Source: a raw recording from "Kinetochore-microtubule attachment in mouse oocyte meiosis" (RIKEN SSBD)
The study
The authors ask how the stability of kinetochore-microtubule attachments is controlled in space and time during meiosis I in mouse oocytes, including the roles of chromosome stretching, Aurora B/C kinase and phosphatase at kinetochores.

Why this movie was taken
It is one of several live confocal recordings of oocytes expressing an outer and an inner kinetochore marker, made at different stages; the collection allows the two markers' positions to be compared. The folder says meiosis II, while the archive title says meiosis I; the stage at the first frame is not recorded. No drug treatment is stated; the meaning of "Nuf" in the file name is not explained. Left: Hec1-mEGFP (green, outer kinetochore) and tdTomato-CENP-C (magenta, inner kinetochore), maximum projection of 30 planes 0.5 µm apart, so depth is lost and spots may overlap. Right: transmitted light, middle plane only. 0.060 µm per pixel, 27 µm field; 22 frames about 1 min apart, 0 to 20.91 min. Three frames are missing and black. Whole-field jumps are probably microscope re-centring. Smoothed, gamma 0.8, fixed contrast; bleaching uncorrected. The recording was not chosen for an event and may be uneventful.

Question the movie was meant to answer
How are the inner and outer kinetochore markers placed relative to each other, and do their arrangement and positions change over the recording?

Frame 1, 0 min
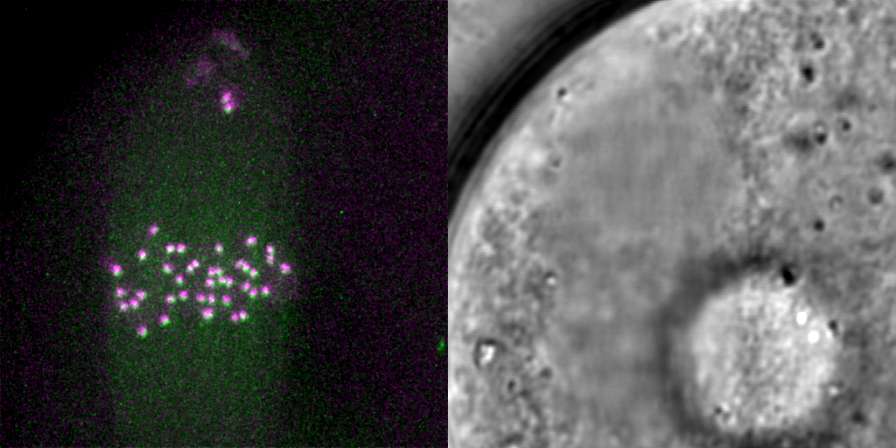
This is a mouse oocyte with a large, barrel-shaped meiotic spindle. Diffuse Hec1-mEGFP fills a zone about 11 µm wide that matches the granule-free cytoplasm in transmitted light, as expected where microtubules exclude organelles. Within it, CENP-C anchors each kinetochore to centromeric chromatin, while Hec1, part of the Ndc80 complex, grips microtubule ends. Pulling on a correctly attached kinetochore should place Hec1 poleward of CENP-C, whereas Aurora B/C destabilises wrong attachments and phosphatases help stabilise correct ones. The recording tests whether this layered arrangement and the kinetochores' positions hold over about 20 minutes.

Most chromosomes are now congressed: roughly 40 kinetochores occupy a band about 6 µm deep across the spindle. Both 20 meiosis I bivalents and 20 meiosis II chromosomes would give about 40, so the count does not fix the stage. Most spots carry both markers, but Hec1 lies about 0.1 µm to the same side of CENP-C at both edges of the band, so most of that offset is probably a shift between the channels and does not show tension.

One close doublet lies about 10 µm away, near the cortical end, probably an unaligned chromosome, beside diffuse CENP-C of unclear origin. Its two spots are only about 0.6 µm apart, close to the spacing of unstretched sister kinetochores early in prometaphase of mouse meiosis II (PMC6680117), so it leans toward meiosis II. The large round body beside the spindle may be an injection oil droplet.

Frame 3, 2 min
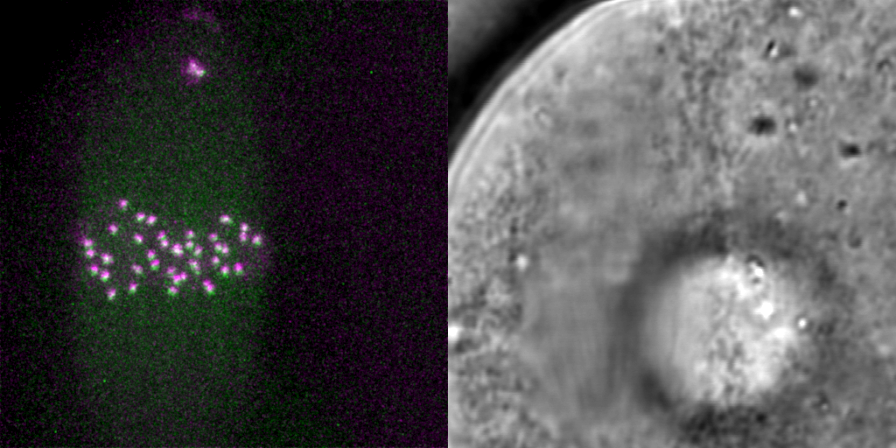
The spindle holds its chromosomes in a nearly steady alignment, with no sign of anaphase. The whole field shifts, but the kinetochores largely keep their neighbours and the band keeps its width. Its depth drops slightly, from about 6 to 5.5 µm, with the lower-edge kinetochores moving a little toward the others. That could be small chromosome adjustments, or just spindle tilt in projection, so it is only a hint of tighter alignment.

Hec1 and CENP-C stay paired on the kinetochores. Hec1 is offset the same way on both sides of the band, as a shift between the channels would make it, so tension cannot be read from individual spots.

The isolated chromosome near the cortical end does not congress. It slips perhaps 0.3–0.4 µm farther from the band, mostly in the first minute, a change small enough for tilt to contribute. Its two spots turn from roughly along the spindle axis to oblique and slightly less separate, so it is swivelling or tilting in depth. Probably it lacks a stable connection to the opposite pole, which Aurora B/C-driven detachment could help correct, but no reattachment is visible.

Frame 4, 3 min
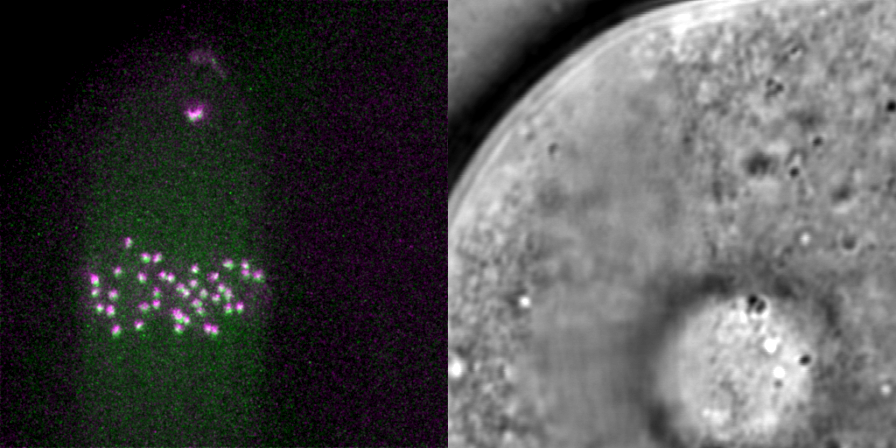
The spindle keeps its chromosomes aligned, and there is no sign of anaphase. The band stays about 5.5 µm deep and most kinetochores keep their neighbours through the whole-field shift, so the slight tightening suggested earlier does not clearly continue. CENP-C and Hec1 remain paired at every aligned kinetochore that can be resolved, with no change in how they are placed.

The isolated chromosome near the cortical end continues to turn: its two kinetochores, oblique a minute ago, now lie nearly side by side across the spindle axis. It also sits about 0.35 µm closer to the band, too little to call congression, since tilt could produce it. Side-by-side kinetochores could both be held by fibres from one pole, a wrong attachment that Aurora B/C would be expected to destabilise, but a loosely attached chromosome could also swivel like this.

The diffuse CENP-C beyond it now appears as a faint arch without clear Hec1 spots, so it does not look like another intact kinetochore pair. Its place at the spindle end makes material associated with the pole the likelier reading.

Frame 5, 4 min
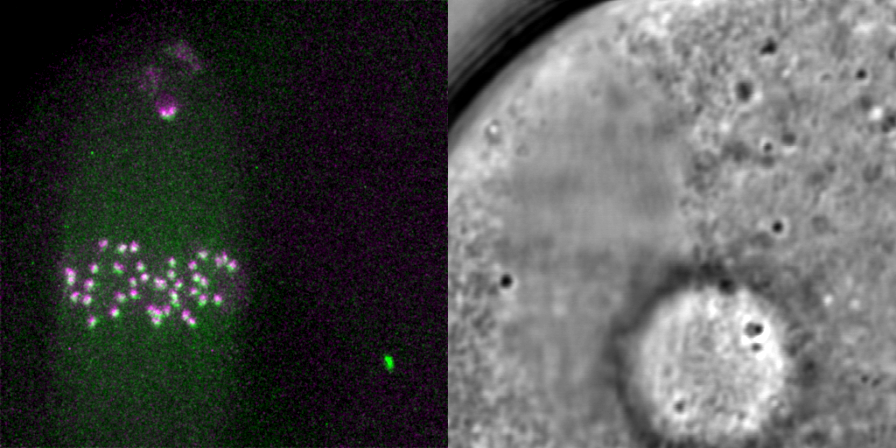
The isolated chromosome edges toward the aligned band while the spindle brings one outlying kinetochore into line. The isolated chromosome comes about 0.5 µm closer in this minute, a second small step in the same direction as the last, although it is still nearly 10 µm from the band's centre and a tilt could add to it. Its two kinetochores lie side by side in a compact CENP-C mass, with Hec1 brightest on the side facing the band. That weakens my suggestion of a hold by the nearer pole, though overlap and a shift between the channels limit the reading.

In the band, the kinetochore nearest the cortical side, which stuck out at 3 min, moves about 0.6 µm inward relative to its neighbours. Band depth therefore falls from about 5.3 to 4.7 µm. This is probably a local attachment adjustment, and there is no anaphase.

The diffuse CENP-C has changed from an arch into two patches at the cortical end, without kinetochore spots, so they probably mark the spindle pole. A separate haze flanks the aligned band and hugs the isolated chromosome, where weakly labelled chromosome arms are plausible.

A new bright Hec1-only spot outside the spindle lacks CENP-C, so it is probably not a kinetochore.

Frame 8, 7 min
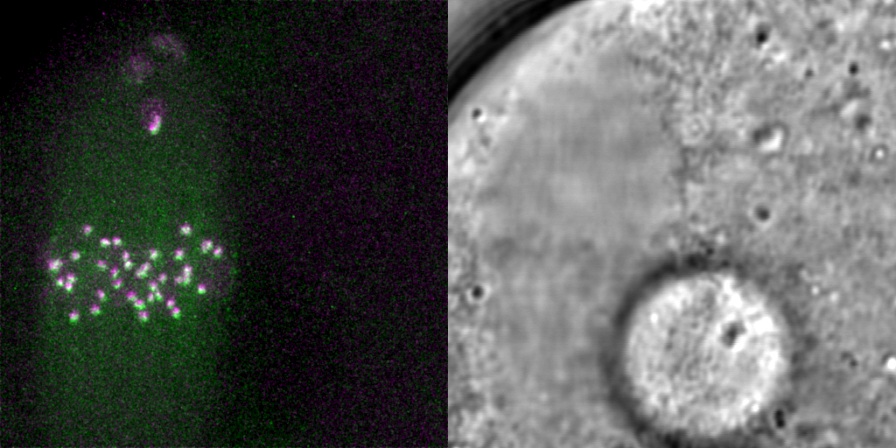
The isolated chromosome is now clearly moving toward the aligned band, making the small steps before it look like the start of congression. Over three unobserved minutes, its bright kinetochore signal has closed the gap by about 1.3 µm, while the two diffuse CENP-C patches near the cortical pole stay roughly in place. Because it moved relative to both, simple spindle tilt is an unlikely cause. The chromosome has turned to lie along the spindle axis, with its two kinetochores leading and a CENP-C haze trailing, as if pulled or carried kinetochore-first. It may have engaged microtubules from the far pole or be gliding along neighbouring fibres. The haze attached to it fits weakly labelled chromosome arms.

The aligned chromosomes keep adjusting: two kinetochores on the cortical side now stick out, and band depth returns from about 4.7 to 5.3 µm. The earlier tightening was therefore probably a fluctuation. Hec1 and CENP-C stay paired throughout the band, and there is no anaphase. The Hec1-only spot is gone, so it was not a stable spindle structure.

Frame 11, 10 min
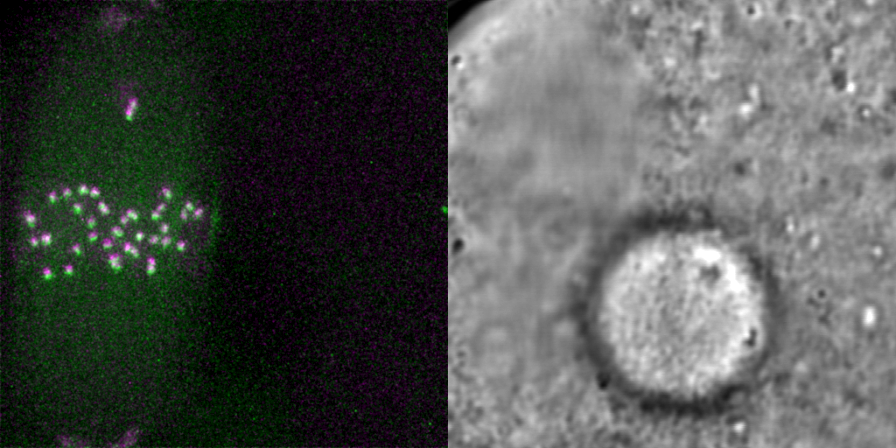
The isolated chromosome keeps congressing, and its motion now looks sustained. Measured against kinetochores in the band, it has come about 1.7 µm closer in three minutes, speeding up from about 0.25 to 0.9 µm per minute. In other mouse oocytes in meiosis II, chromosomes far from the equator also moved at about 1 µm per minute (PMC6680117). Its doublet stays in line with the spindle axis with the CENP-C haze trailing, which fits either pulling by fibres from the far pole or motor-driven gliding along neighbouring fibres.

The diffuse CENP-C near the cortical pole does not follow. Similar patches have come into view at the opposite end, each set about 12–13 µm from the band. This symmetry supports pole-associated material, perhaps around microtubule-organising centres.

Within the band, several kinetochores on the cortical side shift about 0.6–0.9 µm poleward and form a row, while the depth stays near 5 µm. Attachments are still adjusting, without anaphase.

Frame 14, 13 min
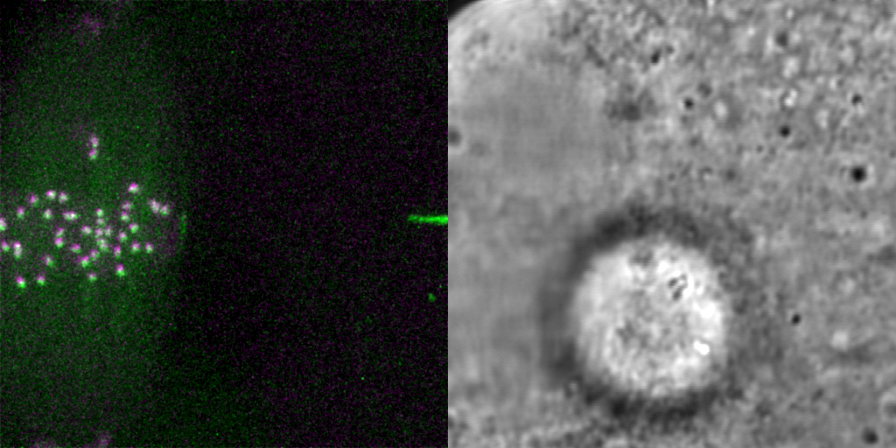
The isolated chromosome keeps congressing, about 2.2 µm closer to the band in three minutes, measured against aligned kinetochores. Its advance is uneven, about 0.55 µm in the first minute and then roughly 0.8 µm per minute across an unseen minute. It leaves the cortical polar CENP-C patches behind, which supports my reading that they are pole-associated. The leading kinetochore now lies only about 2–2.5 µm from the band's near edge. Its two spots remain in line with the spindle axis, about 0.7 µm apart and without clear further separation, so pulling toward opposite poles is not established. Motor-driven gliding still fits. Faint Hec1-mEGFP streaks along the axis may mark microtubule bundles, but they are barely above background.

The aligned chromosomes also shift locally: one cortical-side kinetochore and one lower kinetochore move outward by about 0.5 µm, deepening the band slightly, to about 5.5 µm, without anaphase. The bright Hec1-only rod outside the spindle lacks CENP-C and is probably an aggregate, brought into view by the field shift.

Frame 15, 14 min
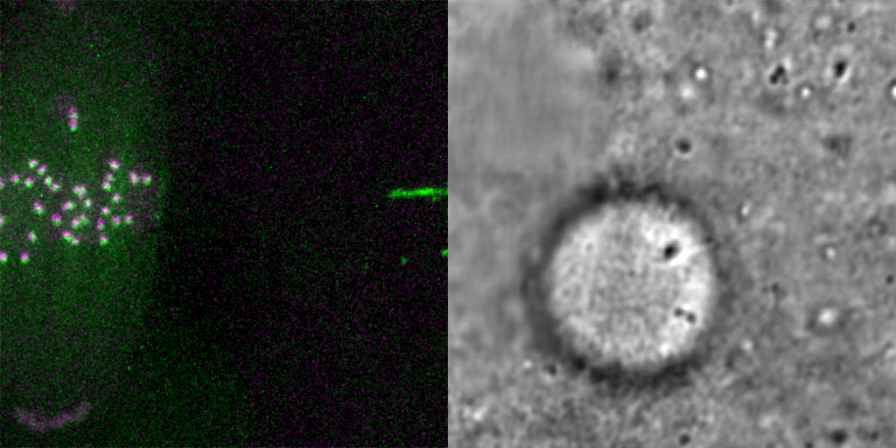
The isolated chromosome pauses just short of the aligned chromosomes. The whole field shifts, and relative to neighbouring aligned kinetochores the doublet moves less than about 0.2 µm, with its leading end still 2–2.5 µm from the band's near edge. After the faster approach seen earlier, this fits stop-and-go congression, although one minute cannot separate a brief pause from a true stall. The doublet stays axial, with CENP-C haze trailing and its spots about 0.6–0.7 µm apart. There is no stretching to suggest pulling from both poles yet: aligned sister kinetochores in other meiosis II oocytes stand about 1.6 µm apart (PMC6680117).

The far pole now shows its CENP-C signal as a continuous crescent about 12–13 µm from the band, bowed away from the chromosomes. It supports pole-associated material, probably around microtubule-organising centres, and suggests a spindle roughly 25 µm long. The shift brought it into view; it did not newly form.

Within the band, depth stays near 5.5 µm while one lower-edge kinetochore appears to move inward by about 0.4 µm. Attachments keep adjusting, without anaphase.

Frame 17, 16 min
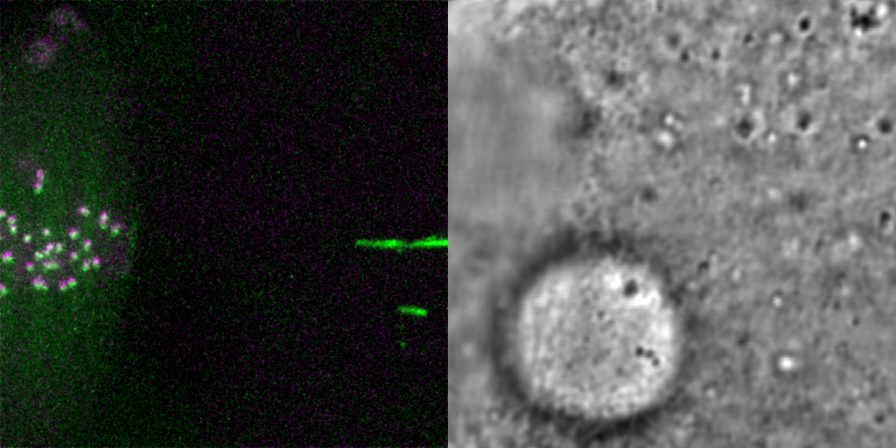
The isolated chromosome resumes congression, so the standstill at 14 min was a brief pause rather than a true stall. Measured against aligned kinetochores that keep their arrangement through the field shift, its doublet moves about 0.7 µm toward them in two minutes, roughly 0.45 µm in the first and 0.25 µm in the second. This is slower than its earlier bursts. Its leading end is now about 1.5 µm from the band's near edge, down from about 2.1 µm.

The doublet stays axial, its spots about 0.7 µm apart, with CENP-C haze still trailing. Hec1 is about equal on the two spots in the first of these minutes and brighter on the leading one in the next, a difference too variable to read as a change in attachment. Without added stretch, pulling from both poles remains unproven; gliding along neighbouring fibres is still plausible.

The cortical polar CENP-C, back in view as two patches about 12–14 µm from the band's centre, stays behind, as expected for pole-associated material. The band's apparent narrowing partly reflects lower kinetochores leaving the field; those still visible remain aligned, without anaphase.

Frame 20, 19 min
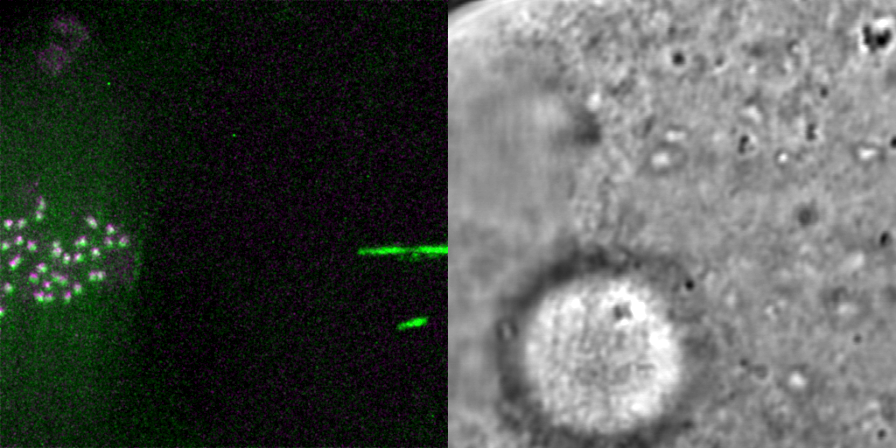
The isolated chromosome has nearly finished congressing. Measured against aligned kinetochores, its doublet advances about 1–1.2 µm in three minutes, but most of it in one burst: roughly 0.2–0.3 µm, then 0.8–0.9 µm, then less than 0.1 µm. Its leading end now lies within about 0.5 µm of the level of its nearest aligned neighbours, down from about 1.5 µm. Stopping there is what balanced forces near the spindle equator would produce, but an earlier pause makes one still minute weak evidence.

The doublet tilts slightly and its spots stand about 0.7 µm apart, no wider than before, with faint CENP-C haze still trailing. Without stretch or Hec1 at both outer ends, the chromosome has reached the plate without visible evidence of bipolar attachment; motor-driven gliding before biorientation remains plausible.

The other visible kinetochores hold a band about 4.5–5 µm deep, with minor local shifts and no anaphase. Polar CENP-C changes shape but stays about 13 µm away, as pole-associated material should.

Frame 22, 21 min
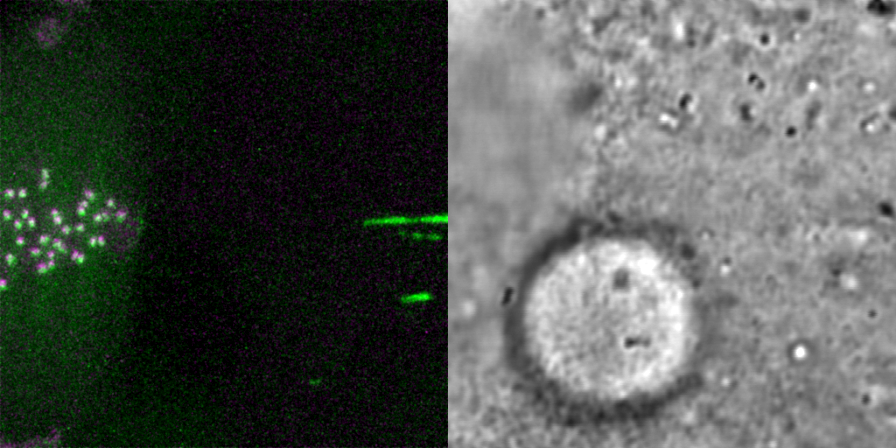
The late chromosome has now stalled, so the slowing seen at 19 min has become a stop. Relative to its nearest aligned neighbours its doublet slips back by about 0.25 µm and recovers most of it, with the leading end still about 0.3–0.5 µm poleward of them. Its spots stay 0.6–0.7 µm apart, along the spindle axis and without stretch, so the recording ends without visible evidence of biorientation. Balanced forces near the equator or another pause would look the same.

The other kinetochores keep a band about 4.5–5 µm deep between polar CENP-C regions 12–13 µm away on either side, with only slight shifts or tilt and no anaphase. CENP-C and Hec1 remain paired throughout, so over 21 minutes the main change is one chromosome joining the plate.

A solitary doublet this close resembles unstretched sister kinetochores of a meiosis II chromosome, about 0.5 µm apart before biorientation and 1.6 µm at metaphase II in other oocytes (PMC6680117). A meiosis I univalent remains possible; a bivalent fits less well.

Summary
Kinetochores link chromosomes to spindle microtubules: CENP-C sits at the centromere, and Hec1 binds microtubule ends. Known Aurora B/C and phosphatase activities tune those links but are not seen here.

At 0 min, most of the roughly 40 kinetochores lie in a band 5–6 µm deep, with one doublet about 10 µm from its centre, near the cortical pole. Until 2 min the doublet turns without approaching; from 2 to 4 min it edges in by nearly 1 µm. Between 4 and 7 min it is clearly congressing, kinetochore end first with CENP-C haze trailing. It advances unevenly at up to about 0.9 µm per minute, pauses at 14 min, resumes by 16 min and makes its last burst before 19 min. By 19–21 min it has stopped within about 0.5 µm of its nearest aligned neighbours, roughly 3 µm from the band centre, after about 7 µm of travel. Motors gliding it along fibres, or pulling from the far pole, could explain this. Aligned kinetochores shift locally by 0.4–1 µm, and there is no anaphase.

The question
The movie answers partly. Hec1 and CENP-C stay paired on kinetochores throughout. The obvious offset, Hec1 about 0.1 µm to one side, points the same way at both band edges and in sister recordings with differently oriented spindles, so it is mainly a shift between the channels. Averaged over many kinetochores, a small layering remains: relative to the mean offset, Hec1 lies a few hundredths of a micrometre poleward on both sides of the band, as outward-facing attachments would give, with no systematic change over time. It cannot be read from single spots. Positions do change: the band persists with fluctuating depth, while the isolated doublet joins it (compare 4, 10, 16 and 21 min). Its spots stay about 0.5–0.75 µm apart and never stretch, so biorientation is unproven. Projection, overlap and part of the band leaving the field limit marker separation. The close doublet favours meiosis II, as the folder name says, but does not prove it.

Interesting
1. The late chromosome approaches the plate without visible stretch, perhaps by lateral gliding before biorientation. In other mouse meiosis II oocytes, sister kinetochores near the poles are often attached to one pole and close together, and stand about 1.6 µm apart once at metaphase (PMC6680117). In human cells, congressing chromosomes have been reported as already bioriented and stretched (PMC12540835), which this one does not resemble. The motion is well supported; the mechanism is a guess. Imaging microtubules and chromatin in three dimensions while inhibiting CENP-E would test it.

2. Diffuse CENP-C lies about 12–13 µm from the band at both ends (10 min, 21 min) and stays behind when the doublet moves. Sister meiosis II recordings show it at their poles too, so it is not a stray chromosome. It may bind pole-associated material, although expression or tag artefacts are possible. I am confident of a polar location, less so of its identity. Pericentrin and endogenous CENP-C staining, plus tag-only controls, would help.

3. Hec1-only rods appear outside the spindle and persist at 16 and 21 min. A sister meiosis I recording has many Hec1 filaments in the cytoplasm, so these are probably assemblies of excess Hec1; field shifts prevent saying when they formed. Confidence is moderate. Varying Hec1-mEGFP dose and staining for Ndc80-complex partners and tubulin would distinguish aggregates from microtubule-bound structures.

